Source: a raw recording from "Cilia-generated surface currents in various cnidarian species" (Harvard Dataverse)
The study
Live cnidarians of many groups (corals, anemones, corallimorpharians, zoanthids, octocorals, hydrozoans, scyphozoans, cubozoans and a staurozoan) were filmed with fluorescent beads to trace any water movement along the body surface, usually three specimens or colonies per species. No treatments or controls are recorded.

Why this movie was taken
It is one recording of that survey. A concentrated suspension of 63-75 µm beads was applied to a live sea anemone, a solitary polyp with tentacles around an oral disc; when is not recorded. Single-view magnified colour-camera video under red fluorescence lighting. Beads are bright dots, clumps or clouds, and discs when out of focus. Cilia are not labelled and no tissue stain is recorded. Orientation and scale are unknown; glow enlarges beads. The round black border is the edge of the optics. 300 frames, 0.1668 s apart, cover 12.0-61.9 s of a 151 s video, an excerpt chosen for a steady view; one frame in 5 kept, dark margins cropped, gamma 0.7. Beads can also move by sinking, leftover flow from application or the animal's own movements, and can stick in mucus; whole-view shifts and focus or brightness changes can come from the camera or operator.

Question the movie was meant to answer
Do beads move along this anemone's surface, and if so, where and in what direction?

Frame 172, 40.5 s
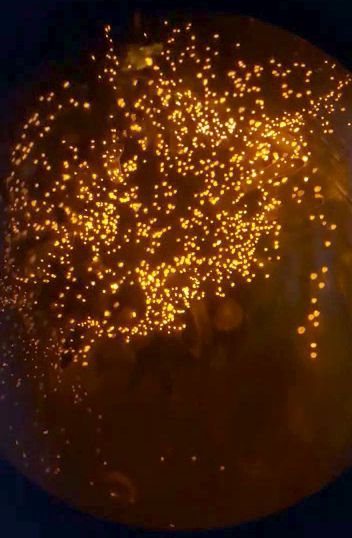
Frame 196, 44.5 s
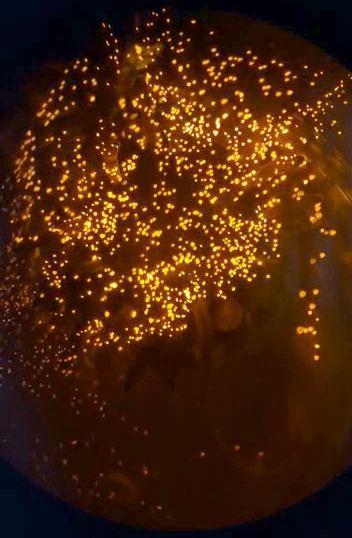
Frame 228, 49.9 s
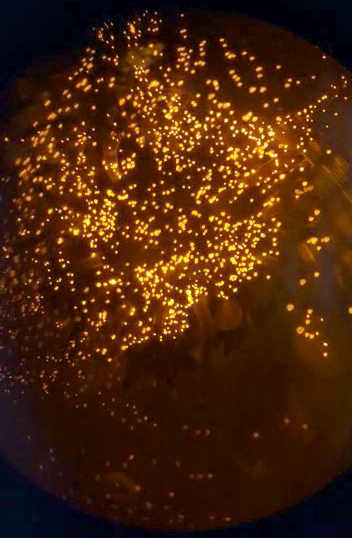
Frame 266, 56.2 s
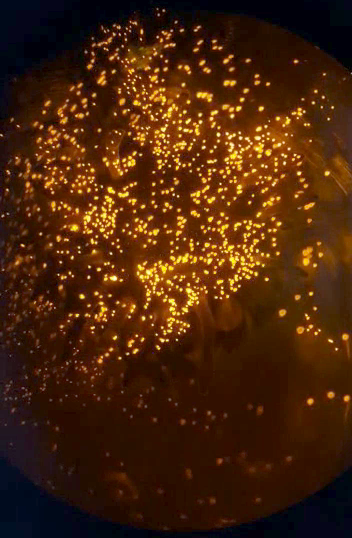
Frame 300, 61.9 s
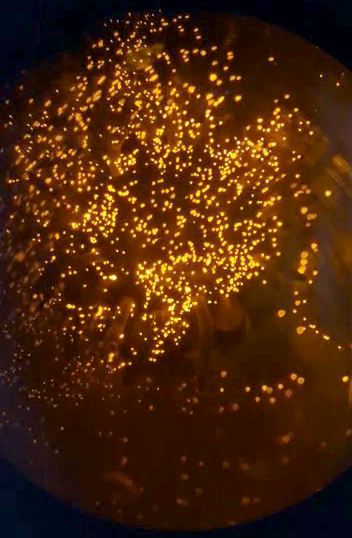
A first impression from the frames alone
Small beads creep toward the outer end of a tentacle while larger or brighter neighbours hold. Seen: from about 40 s a few small beads move slowly outward along one smooth finger-like structure and gather at its outer end, while bright beads nearer the disc stay attached. Established: tentacle cilia in some anemones carry particles tipward. Inference: this is one of only two places where transport at the tissue surface is plausible. The selectivity could reflect weak cilia moving only loosely held beads. Few beads are involved, the structure itself shifts slightly, and passing water could drag them.

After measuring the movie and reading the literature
Beads creep outward, but tentacle cilia are unproven
In one spot beside this anemone, 24 of 46 long-tracked beads were chosen as creeping outward while 22 stayed put, but the creepers were not measurably smaller or dimmer, did not stop at a tip, and could not be tied to a tentacle, so drifting water remains the likelier but unproven cause.

A tentacle that carries particles to its tip should do so along its own length, whichever way it points. The first reader thought one near-side tentacle did this with small beads only.

First, what could not be tested or went against me. There is no depth information, no arrested-cilia control and no tentacle outline to fix coordinates to. I expected creep driven by water to follow nearby streams; over 12 time windows it did not do so significantly (rho 0.29 and 0.11), and it went opposite to the central disc stream (rho -0.60, p=0.04). In the only other independent recording, slow tracks were mainly outward in 6 or 7 of 8 sectors, depending on the copy. Both results leave room for outward surface transport or for beads sliding down a slope.

The motion itself is real. In the near-side lobe, 24 of 46 classified long tracks crept outward while 22 held, and 17 of the 24 passed within 8 px of a held bead. Neither camera drift nor a shift of the whole patch can do that, and frame-skipping cannot either; but a flat view cannot show whether the creepers touched tissue.

The details fail. Creepers and held beads did not differ significantly in brightness, contrast or size. Beads in the outer box rose from 0 to 8, but none sampled was at rest, and six were moving at about 2.5 px/s at the end. Outward movers were present from the start. The clearest finger nearby showed no coherent transport.

The case for passive drift is the animal-wide pattern in this movie: beads on the right crossed inward (5-19% of track-windows outward), those at lower left and bottom outward (82-100%), for all five disc centres tried. The creep also turned by tens of degrees and slowed and recovered, while held beads barely moved after the start. In the last two windows it matched the upstream disc stream within 5 degrees, but elsewhere differed by up to 38. I put drift at about 55%; cilia, sinking and tissue or mucus movement share the rest. The cause is inferred, and the claim covers one lobe of one movie.

Clips labelled specimens 1 and 3 are one scene at a 3.5-fold different rate (24 of 24 frames matched), so playback speeds are uncertain.

The nearest paper, which I opened, is the source study PMC13111671: it reports no surface-associated flow in Anemonia. What this movie adds is visible bead creep of undecided cause, not evidence for tentacle cilia.

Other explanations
1) Weak surface ciliary transport outward, on tentacle or margin (about 15%). For: motion past held neighbours; outward on this side; outward in most sectors of the other recording; no significant following of nearby streams. Against: inward on the right in this movie, turning direction, no traceable tentacle axis, source paper reports no surface flow in Anemonia. Cilia were not seen or tested.
2) Sinking down a sloping margin (about 15%). For: beads are denser than water (1.090 g/cm3 stated for 63-75 um); would give outward motion whatever the water does, including in the other recording. Against: direction turns over time; slope unknown, not tested.
3) Extension of a tentacle or a mucus sheet carrying beads together (about 15%). For: the last outer beads move with alignment 0.99. Against: interspersed held beads drift the other way; no moving outline seen. Not tested.
4) Camera or tracking artefact alone (<1%): held neighbours, visible by eye.

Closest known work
PMC13111671 (opened): the source study. Same: beads on Anemonia, same archive; it reports no surface-associated flow in the genus. Differs: this movie has visible bead motion; what is left as new is only a measured two-population creep of unknown cause in one lobe of one movie. Not opened, seen as search abstracts only: PMC7200650 (ciliary vortices on the coral Porites, with arrested cilia) and PMC13319206 (epidermal cilia and flow in black corals); different animals.

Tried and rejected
Whole-view drift alone (held neighbours move the other way). Brightness, contrast and size selectivity (no significant difference). Accumulation at a tip (no sampled held track in the outer box). Alternative finger at x 84-122, y 302-345. My own earlier claim that creep follows the nearby stream: not upheld by correlation. Choice of disc centre: five tried, same main sectors. A first match of movies #1 and #3 with the wrong shift sign was redone. Further searches found nothing closer.
Excerpting: one frame in 5, gamma 0.7 and a 50 s excerpt could not create opposite motions of neighbours, but could hide whether beads later stop or leave; the two-dimensional view mixes depths and could place drifting beads over tissue they do not touch. Scale and true playback rate are unknown.

